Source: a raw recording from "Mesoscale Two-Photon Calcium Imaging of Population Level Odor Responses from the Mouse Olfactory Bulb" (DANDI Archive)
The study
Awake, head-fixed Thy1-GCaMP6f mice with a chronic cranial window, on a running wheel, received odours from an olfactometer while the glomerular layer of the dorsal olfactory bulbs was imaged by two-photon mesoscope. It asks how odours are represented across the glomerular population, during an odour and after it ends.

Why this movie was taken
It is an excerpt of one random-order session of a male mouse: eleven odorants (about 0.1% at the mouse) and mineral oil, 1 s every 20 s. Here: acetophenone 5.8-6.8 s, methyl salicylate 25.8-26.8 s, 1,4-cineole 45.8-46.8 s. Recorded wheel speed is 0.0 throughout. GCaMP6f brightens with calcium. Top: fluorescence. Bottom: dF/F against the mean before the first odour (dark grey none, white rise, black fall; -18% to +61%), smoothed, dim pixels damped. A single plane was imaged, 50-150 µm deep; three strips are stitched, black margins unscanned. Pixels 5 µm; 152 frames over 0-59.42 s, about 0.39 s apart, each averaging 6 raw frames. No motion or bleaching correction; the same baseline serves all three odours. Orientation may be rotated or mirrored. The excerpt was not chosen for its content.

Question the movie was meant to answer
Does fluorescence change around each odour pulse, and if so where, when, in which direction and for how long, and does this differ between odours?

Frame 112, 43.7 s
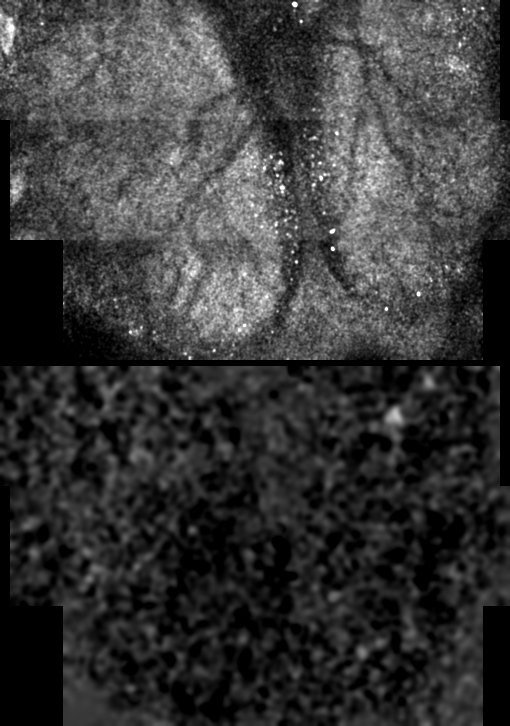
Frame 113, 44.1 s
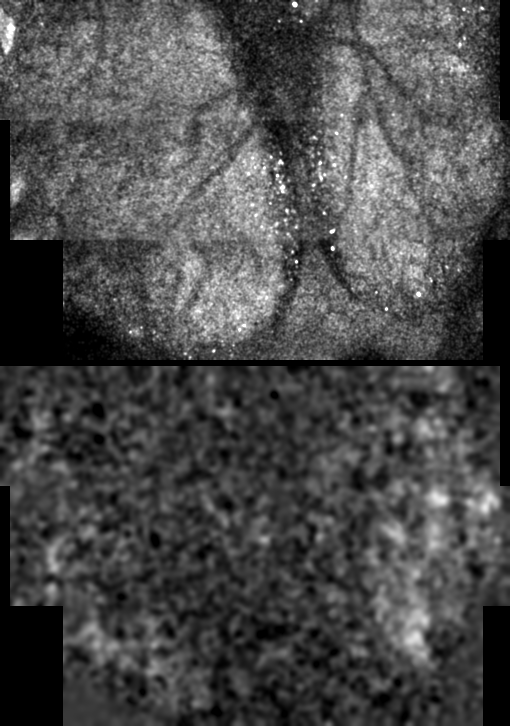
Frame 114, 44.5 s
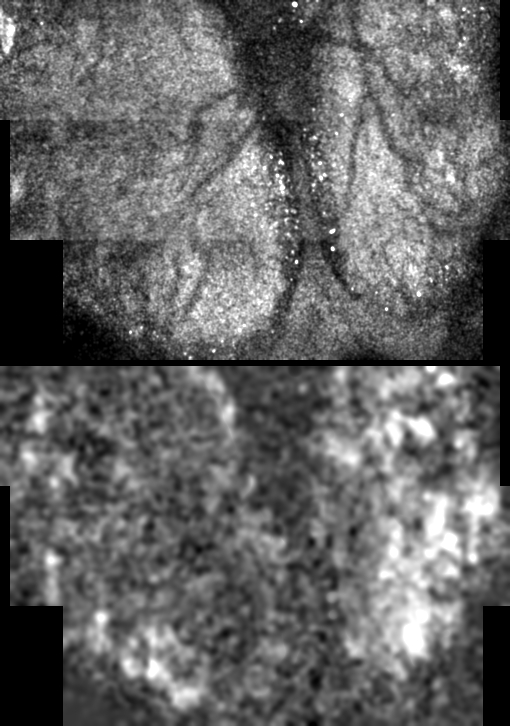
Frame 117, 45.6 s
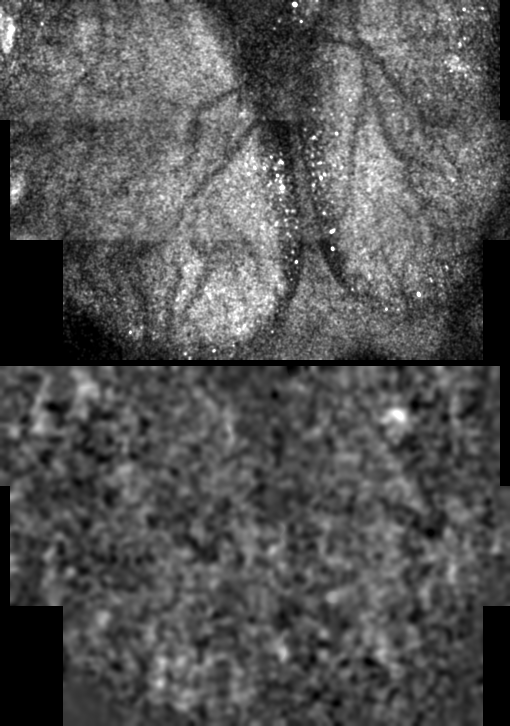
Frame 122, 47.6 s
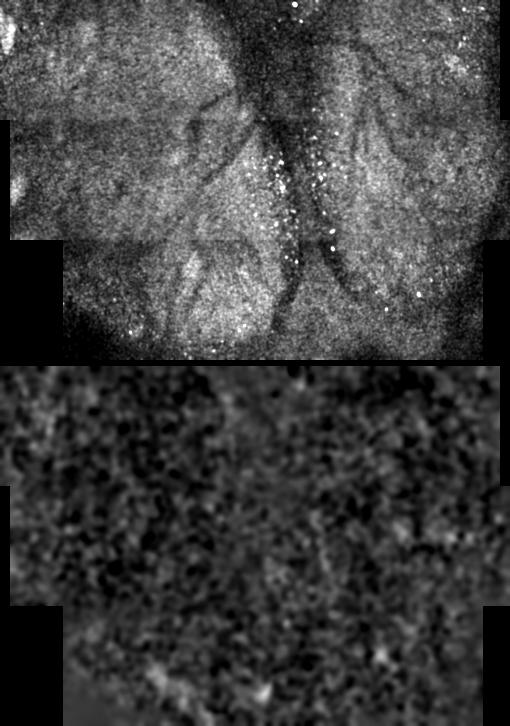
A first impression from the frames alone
A repeating bulb-wide event with nearly the same patch map appears about every 5 s late in the movie, regardless of odour. Seen: flank/rim rises start at about 44.1, 48.8, 54.7 and 59.4 s, so intervals are about 4.7, 5.9 and 4.7 s. The patches largely recur in place. Average rise in the forked-vessel bulb is about 23%, 16%, 18% and 12%. Weaker relatives occur only at 20.9-21.2 and 31.9 s, so the events become more frequent late, and the first of this run precedes cineole. The wheel is still. Inference: sigh- or sniff-bout-locked input, or a slow arousal rhythm, could drive the same mitral/tufted tufts together. A repeated depth shift is the main rival. Four events are too few to prove a rhythm.

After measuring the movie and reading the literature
Odour-free bursts relight the same smell-map patches
In a one-minute clip of a still, awake mouse, many patches of the smell centre brightened together for about a second at least six times outside the odour pulses, in much the same places; brief sniffing, already known to do this, is the likely but untested cause, and a five-second rhythm is not established.

The test that would decide the cause, alignment to breathing, cannot be run: the clip has no respiration, pupil or video record, and no second channel or depth stack. What follows separates what is seen from that untested cause.

Seen: in one still mouse, small patches on the flank of one olfactory bulb and along the rim and medial edge of the other brighten together for one to two seconds. Six complete events occur outside the odour pulses in the minute, at 2.8, 21.2, 32.3, 44.5, 49.2 and 54.7 s, plus a rising final frame. Hot spots chosen from the 44.5 s event alone rise again in 27 of 30 at 49.2 s and 27 of 30 at 54.7 s, but in only 18-20 of 30 in the three weaker events, against 10-24% of random pixels. Fine-scale map correlations among the strong three are 0.69-0.73, while displaced maps reach at most 0.12. The rise is present in raw fluorescence (flank +36 to +57%) and small in the centre of the opposite bulb.

Against the first reader: the intervals are irregular over the minute (CV 0.59), and the apparent five-second run has P = 0.047 before correcting for having been picked out. Counts of 1, 2 and 4 per 20 s, the last including a truncated frame, show no reliable trend. The events are not bulb-wide.

A depth shift is the main artefact. Registration moves at most 0.1 pixel during the events, and 160 bright puncta stay in their quiet range. The same kind of measure rises clearly in two running mice. A small axial shift, or blur of half a pixel, would escape it. Frame averaging and projection cannot create recurring fine-scale maps, though a 60 s excerpt cannot establish a rhythm.

Three of five other movies, from three mice with little wheel movement, also hold off-pulse events with recurring maps, weakly in one. Their maps also appear with odours, and several events follow a pulse by 2-8 s, so carry-over odour may contribute there. Two movies are spoiled by running. None shows a five-second spacing.

Inferred: brief sniff bouts drive many mitral/tufted tufts together (about 70%). The nearest opened paper, PMC3610170, measured sniffing and saw sniff bursts raise mitral/tufted fluorescence across the bulb in clean air in awake mice; PMC13116878 reports a stable airflow- and cholinergic-dependent basal map. What is left here is a sectioned illustration. The passages read of the source paper do not describe it. Verdict: real recurring events, no demonstrated rhythm, cause untested, and an already known kind of activity.

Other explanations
1. Depth shift or motion (about 8%). Against: registration within 0.1 px during the events; 160 puncta rms z 0.95-1.12 in event frames against a quiet range of 0.87-1.15, mean change within 3%. Positive controls: the same kind of measure rises to 1.5-2.3 and 3.3-9.6 in the two running mice (quiet at most 1.21 and 1.31); simulated 0.6 px shift 1.14-1.23 and 0.8 px blur 1.65-1.71. A 0.3 px shift (1.03-1.07) or 0.5 px blur (1.09-1.11) would not be noticed. Gradient/Laplacian/gain predictors explain 1-6% of the event map. For: puncta may lie at another depth, and events hug rims.
2. Laser, detector or stray-light change (under 3% for the patches): field-wide dips at 43.7 and 48.4 s involve the dark midline but cannot make a recurring fine-scale map.
3. Arousal or centrifugal drive without a breathing change (about 12%): fits the cholinergic dependence of the basal map (PMC13116878); not testable here.
4. Intrinsic 5 s rhythm (about 3%): irregular intervals.
5. Lingering or anticipated odour (about 6%): in this clip the 21.2, 32.3, 44.5 and 54.7 s events come 14, 5.5, 18 and 8 s after the last pulse ended, with no fixed lead or lag; 49.2 s is only 2.4 s after cineole. Carry-over is more plausible in some events of the other mice.

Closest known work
PMC3610170 (Blauvelt 2013; opened): awake head-restrained mice, GCaMP2 in mitral/tufted cells, sniffing measured; sniff bursts raise fluorescence across the bulb, including non-responding areas, even in clean air, and the global signal can be used to infer sniff timing. Same: off-odour coactivation in awake mice. What is left here: an optically sectioned example of recurring patch maps in one 60 s clip, without the sniff record; an illustration, not a new finding.
PMC13116878 (opened by passages): stable glomerulus-specific basal map in awake mice, airflow and cholinergic dependent; sustained level, not synchronous events.
PMC7378796 (abstract only): respiration locking of bulb neurons and brain state.
PMC7244196 (abstract only): synchronous infra-slow ensembles, but in the accessory bulb.

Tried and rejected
Rhythm: rejected as unproven (CV 0.59; uncorrected P = 0.047). Circular hot-spot count (30/30): replaced by single-event spots (27/30 and 27/30; weak events 18-20/30). Motion and focus: registration, puncta with simulated and running-mouse controls, map regression; small axial shifts remain untestable. Detector offset: events survive dark-midline subtraction; the black corner sits at the display floor and is uninformative. Sameness with odour maps: in this clip the strongest methyl salicylate and cineole patches lie mostly outside the hot spots, but 2-3 acetophenone patches and several cineole rim patches overlap, the latter possibly because cineole closely follows the 44.5 s event; in mice 126 and 134 odour and off-pulse maps overlap strongly. A check gave no output and was rerun reduced, with the running-mouse control in a check.
Could processing make it? Six-frame averaging (0.39 s) hides single sniffs and blurs onset but cannot create recurring maps. The dF/F baseline contains the 2.8 s event, which can only slightly reduce later values. dF/F inflates dim rims, but rises of 36-57% (flank) and 36-41% (rim) are also present in raw fluorescence. Projection favours its own template frames, so the counts rest on other frames and on shifted-map nulls. A 60 s excerpt cannot establish rhythm or trend.

